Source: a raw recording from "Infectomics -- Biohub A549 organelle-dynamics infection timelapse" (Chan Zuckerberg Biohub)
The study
The archive collects live 3D timelapses of A549 human lung adenocarcinoma cells carrying a fluorescent organelle reporter, imaged on the Mantis label-free and light-sheet microscope. With this marker it filmed uninfected cells (12 fields), Zika virus at MOI 5 (6 fields) and Dengue virus at MOI 5 (12 fields).

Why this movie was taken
It is one of the Dengue fields, recorded as part of the collection and not chosen for what it shows; it may be uneventful. Top panel: light-sheet fluorescence, green = G3BP1, a cytosolic protein that gathers in stress granules. A viral sensor (magenta) is listed, but this well shows only background there, so its cells appear to lack it; no channel reports which cells are infected. Bottom panel: label-free phase of the same field, one plane. 44 frames, 27.6 min apart, from 4 h to 23.8 h after infection, taking the archive's hours post perturbation as the first frame; 0.183 µm per pixel. The fluorescence is a projection that may not span the whole cell depth, shown at gamma 0.7 with fixed contrast; the brightest parts can saturate. Bleaching, drift and focus are uncorrected. Other C2 fields may overlap this one.

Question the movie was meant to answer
No specific question is stated; in general, do G3BP1 distribution and cell appearance change over time after Dengue virus is added, and if so when and in which cells?

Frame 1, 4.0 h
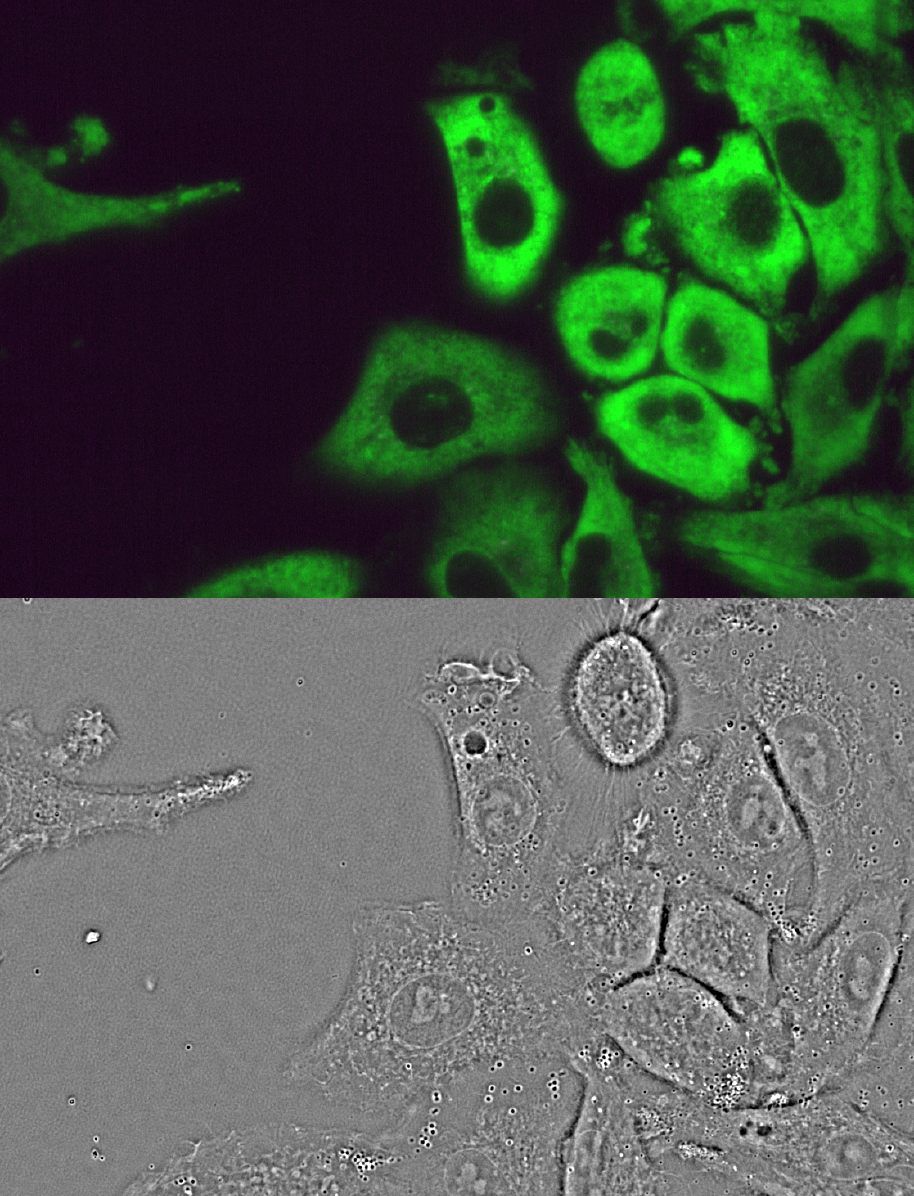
These A549 lung epithelial cells are unstressed by the G3BP1 readout, with the protein spread through the cytosol and no clear stress granules. G3BP1 is an RNA-binding protein. When stress halts translation initiation, typically through eIF2α phosphorylation, untranslated mRNA is released from ribosomes and G3BP1 crosslinks it into granules within minutes to an hour. Dengue translates and copies its RNA genome on remodelled ER membranes. In other work, flaviviruses often restrain granule assembly, and G3BP1 has been found bound to dengue RNA, so infection need not produce granules. The movie can show whether G3BP1 stays dispersed and whether the cells stay healthy, but not which cells are infected.

At 4 h, early for viral protein to have built up, G3BP1 is excluded from nuclei and from the vacuoles of one elongated cell, which ruffles its membrane at one end. Brightness differs between cells, probably through both thickness and reporter expression. Flat cells keep intact nuclei with prominent nucleoli, and several neighbours are packed closely together. One cell has rounded up on radiating retraction fibres and lacks a sharply bounded nuclear void, so it is probably in mitosis, when the nuclear envelope opens, rather than dying.

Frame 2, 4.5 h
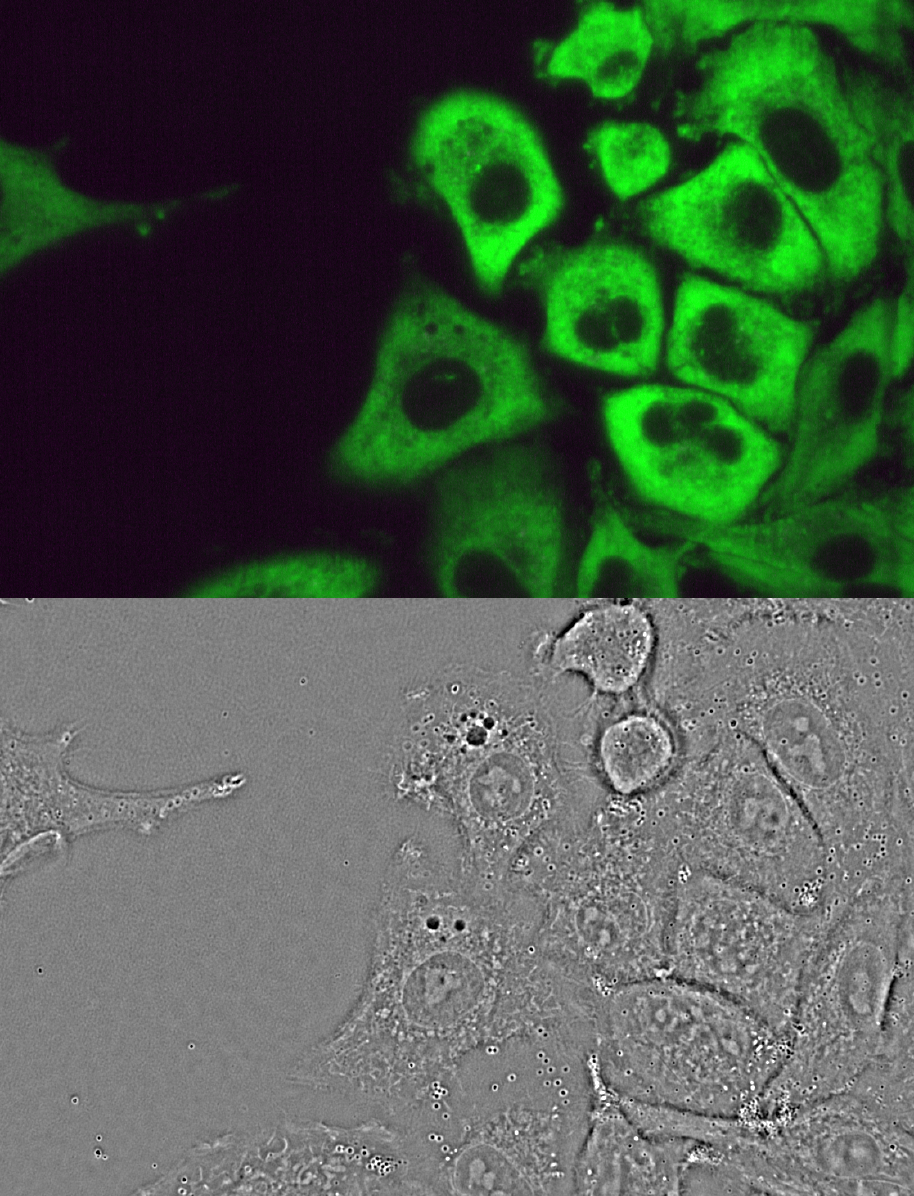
The rounded cell completed mitosis within this 28-minute interval, confirming the earlier reading. Two smaller rounded cells now occupy its place, with small protrusions at their edges, and G3BP1 is already excluded from a compact region in the upper one, which suggests that its nuclear envelope has re-formed. At least this cell, infected or not, could still divide.

The three tightly packed neighbours are spreading: their outlines widen, the deep phase borders between them soften, and their lobed nuclear voids become larger and clearer. They may be early-G1 cells flattening after their own divisions, though this was not seen. The lowest has several voids, so its nucleus is lobed or fragmented into several nuclei.

The elongated cell has reshaped its ruffling end and holds a cluster of phase-dark vacuoles, and the flat cell below it now has two that exclude G3BP1. These are probably fluid-filled macropinosomes. G3BP1 otherwise stays dispersed; one tiny spot beside the elongated cell's nucleus is not convincing as a stress granule.

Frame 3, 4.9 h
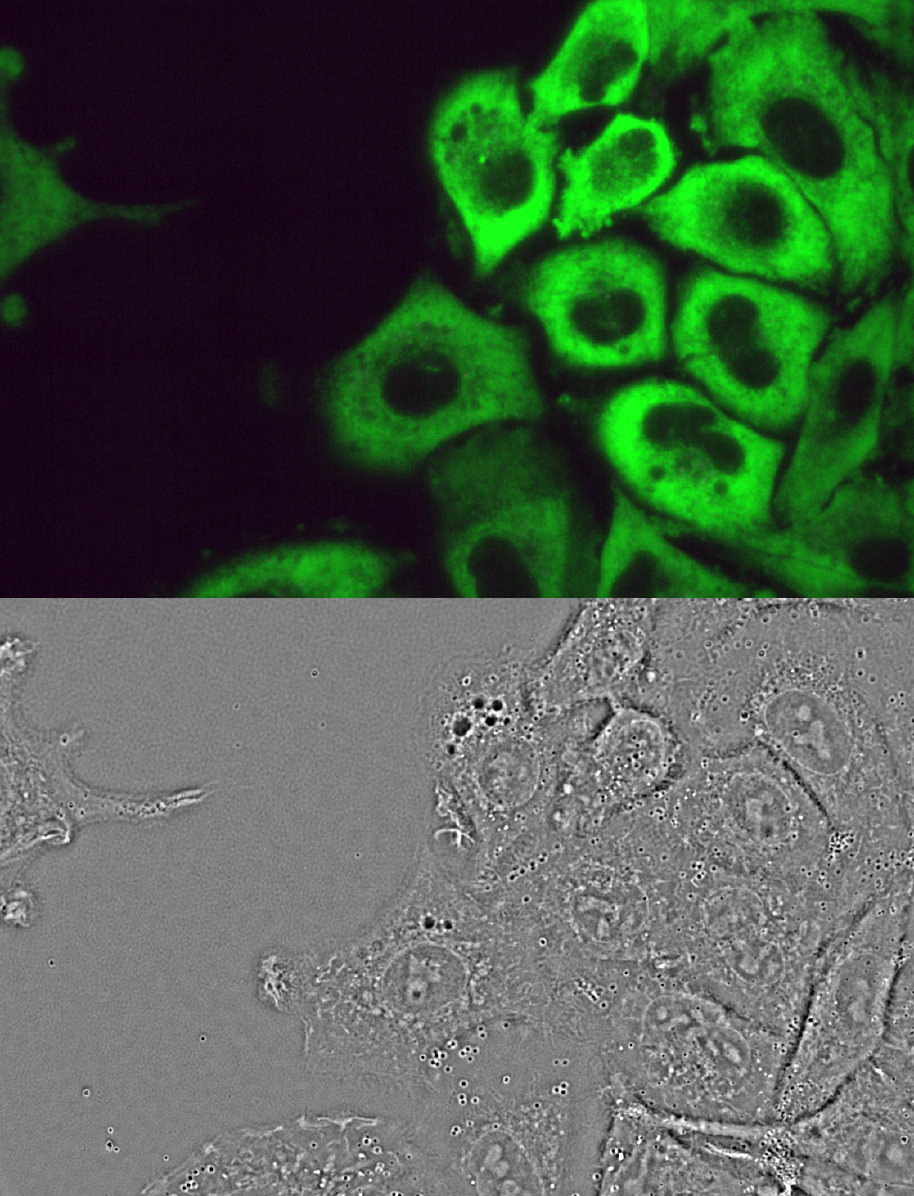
The two daughter cells are leaving mitosis and re-establishing interphase shape. The upper one has spread and flattened, with a clear G3BP1-excluding nucleus containing nucleoli. The lower lags: it remains thicker but now has a nuclear region and a fringe of small protrusions on one side, probably aiding reattachment.

The three neighbours' nuclei look larger and smoother. In the lowest, voids that appeared separate now largely join, favouring one lobed nucleus over several fragments, though focus may contribute. Two small round voids beside it could be micronuclei or vacuoles. This supports early G1, when nuclei expand by importing protein and decondensing chromatin.

At the open edge, the flat cell has pushed out a ruffle while its vacuoles shrank, as macropinosomes often do as they mature. The elongated cell's vacuoles have spread apart. Its perinuclear G3BP1 spot persists, but a lone spot is not a stress-granule response; G3BP1 remains dispersed elsewhere.

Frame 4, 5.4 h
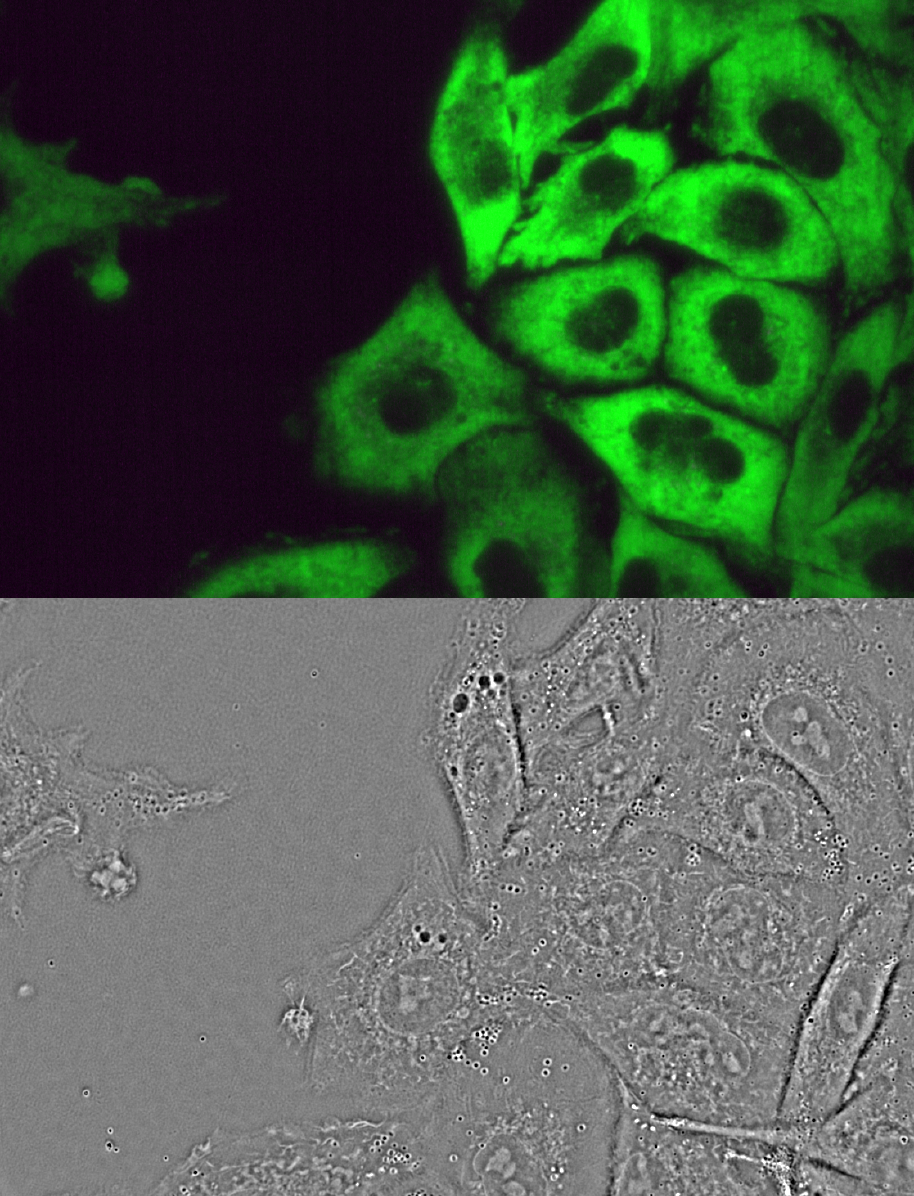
The lagging lower daughter has now caught up with its sister: it has flattened, its nucleus excludes G3BP1 clearly, and its fringe of short protrusions has become finger-like extensions gripping the substrate. So the pair went from rounded mitosis to spread interphase cells in roughly an hour and a half.

The three neighbours keep spreading, and the lowest has drawn out a pointed process toward the flat edge cell, probably by actin-driven protrusion and adhesion. Its nucleus is still lobed. One of the two small round voids beside it has gone and the other is fainter; a vacuole could shrink this way, but a micronucleus leaving the imaged plane would look the same, so their identity stays open.

The elongated cell has narrowed, leaving thick cytoplasm at one end and fewer visible vacuoles. Its perinuclear G3BP1 spot is no longer visible, further weakening a stress-granule reading. At the far open edge, another cell has a rough, G3BP1-filled protrusion, probably a ruffle. G3BP1 remains dispersed, so these cells show motility and post-mitotic spreading, without visible stress.

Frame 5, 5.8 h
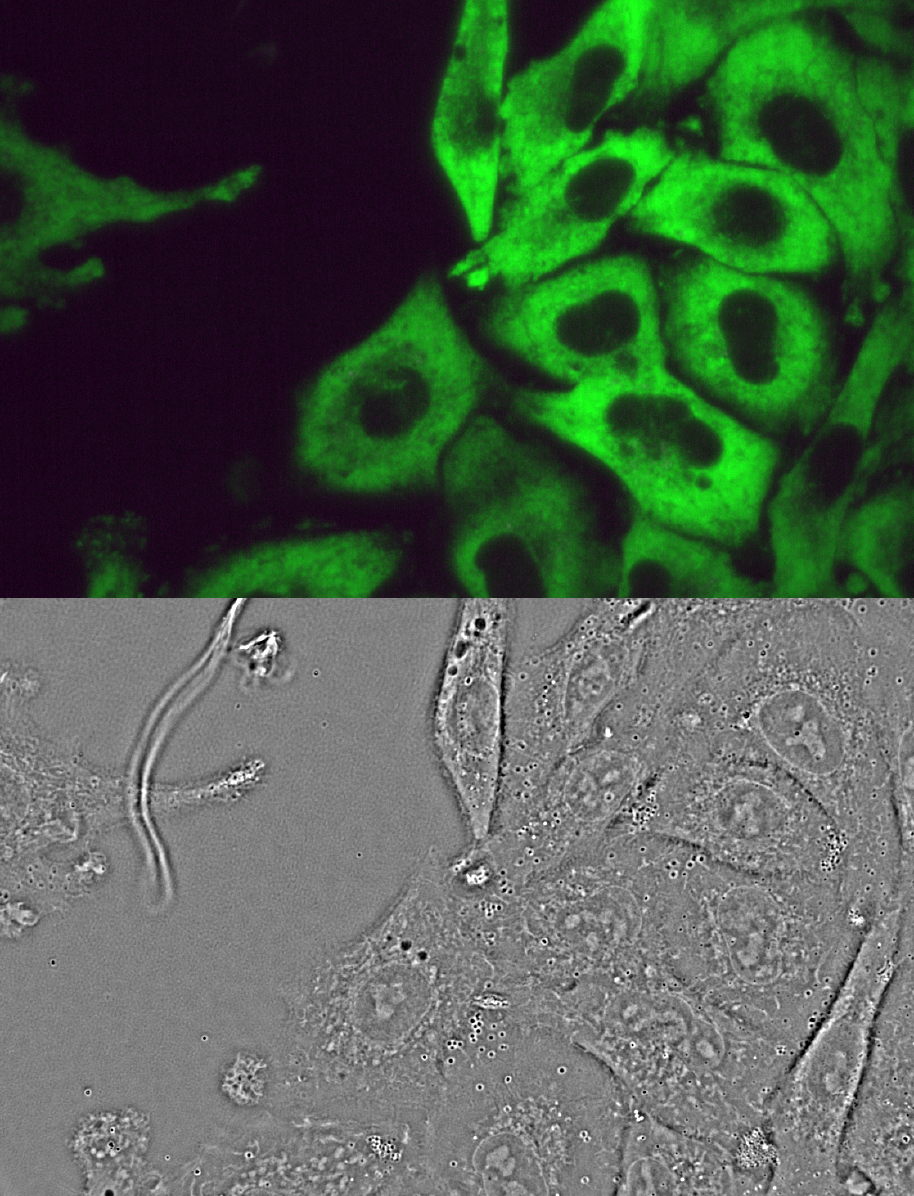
The lower daughter is migrating as an interphase cell little more than an hour after division. Its ragged fringe has smoothed into a long body reaching toward the open space, ending in a thick, G3BP1-filled and phase-bright ruffle, probably an actin-driven leading edge. It occupies ground the elongated cell has given up: that cell has drawn back its lower end, narrowed to a point and gained strong phase edges, as a thicker, contracting cell would.

Across the gap, the isolated edge cell has extended its long process, now with a ruffled tip.

The lowest of the three neighbours has joined the one above it along part of their border. Their G3BP1 runs together there with no dark line, while a cleft still divides the rest, and the lower cell's cytosol is still about a quarter brighter. An opening between the two cytoplasms would look like this; overlapping edges could too, and one frame cannot exclude them. A small round void beside the lowest cell's lobed nucleus is sharp again, so it may be a vacuole or a micronucleus that focus had hidden. Nuclear voids look cleaner, partly perhaps through focus. G3BP1 shows no convincing granules.

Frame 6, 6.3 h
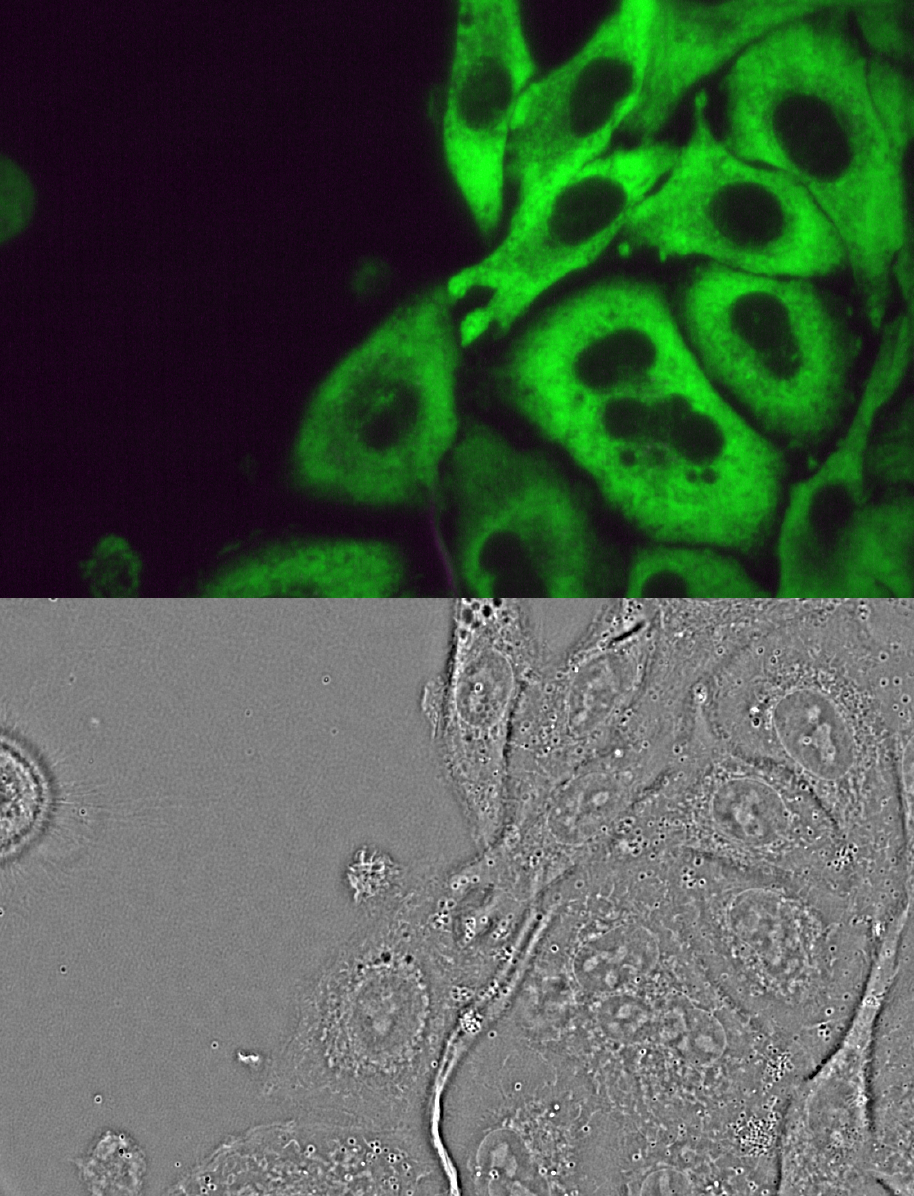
Two of the three neighbours have become one binucleate cell, so the shared G3BP1 border at 5.8 h was probably an opening between cytoplasms. A single smooth outline now encloses both nuclei, the pinch between the cells is gone, and G3BP1, previously about a quarter brighter in the lower cell, has evened out as mixing cytosol would. They may be sisters that never fully separated, whose intercellular bridge widened and regressed. Three tightly packed, lobed-nucleus neighbours would also fit a multipolar division, and the small round voids beside the lower nucleus, now at least three, could be micronuclei, though that mitosis was not seen. Infection is not needed for such a merger: in an uninfected field of this experiment, a binucleate cell is replaced by three packed cells, and a single multinucleate cell then appears to re-form in their place. Virus-driven fusion remains possible but unlikely this early.

The isolated edge cell has withdrawn its long process and rounded up on radiating retraction fibres, probably entering mitosis, though most of it lies out of view. The lower daughter's leading ruffle has split around a gap, probably a fold or large vacuole. G3BP1 remains free of granules.

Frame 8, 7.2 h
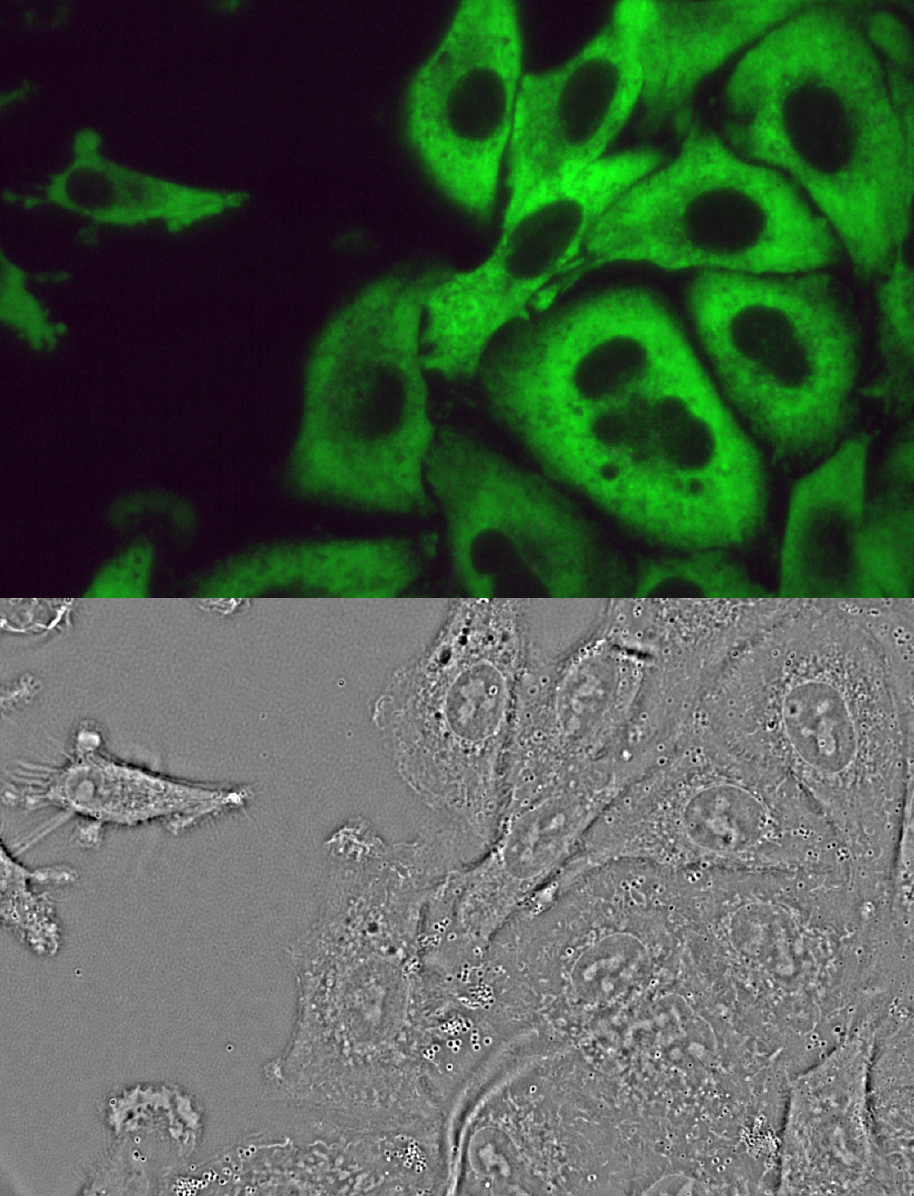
The isolated edge cell has divided, supporting the mitotic reading: two small, separate cells replaced the rounded one within 28 minutes. The upper daughter first put out a blunt, knobbly process, then tapered to a point as G3BP1 became clearly excluded from its nucleus. Fine fibres still anchor it, probably helping it respread. The other daughter lies mostly out of view.

The binucleate cell keeps its single outline and even G3BP1, so the merger is stable. Its lobed nucleus persists; one of the paired small voids beside it has faded, which leaves vacuole versus micronucleus unresolved.

The elongated cell has reversed its contraction, spreading a thin lamella over free space. The earlier-dividing lower daughter closed the gap in its ruffle, making a broad front against the flat edge cell, where contact may restrain its advance. A cell opposite withdrew its long process. G3BP1 stays granule-free through this continued division and movement.

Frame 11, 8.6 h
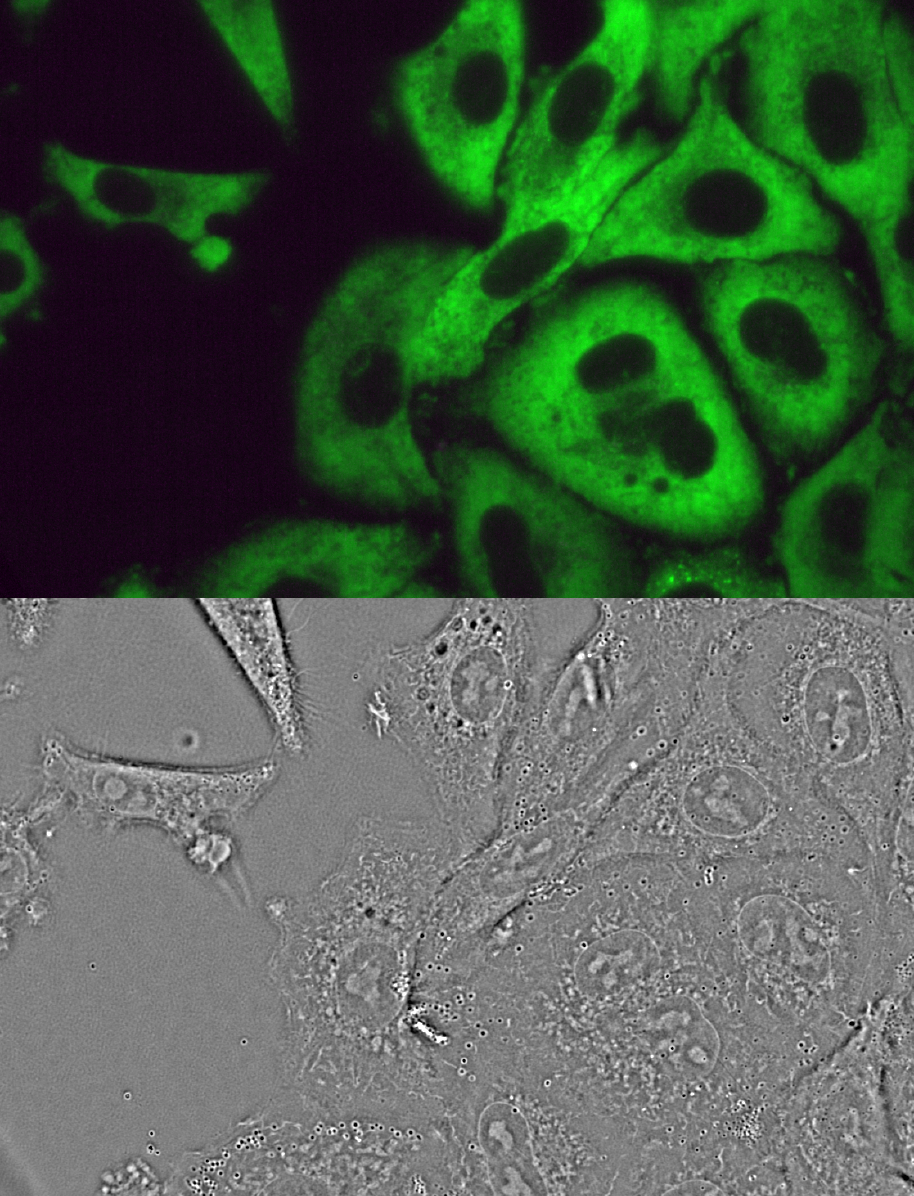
One cell has now assembled G3BP1 granules, the first convincing stress-granule response in this movie. Below the binucleate cell and mostly out of view, it held diffuse G3BP1 through 8.1 h, then showed many bright cytoplasmic puncta at 8.6 h. Assembly within 28 minutes fits G3BP1 condensing with mRNA released as translation initiation stalls. Dengue double-stranded RNA activating PKR could do this, but so could unrelated stress; infection is not reported and neighbours stay dispersed.

The edge-cell daughters are spreading. The upper one broadens around its nucleus, keeping a lobed protrusion and trailing fibres, while its sister now shows a clear nucleus. Another tapered cell has crawled into the gap.

In the binucleate cell, the lower nucleus is becoming compact. One of its lobes, which earlier held nucleolus-like bodies in phase, has given way to granular organelles and hazy, G3BP1-poor cytosol. The folded nucleus probably drew that lobe in as it rounded, although it may have left the plane or always included overlying organelles. The small paired voids remain ambiguous.

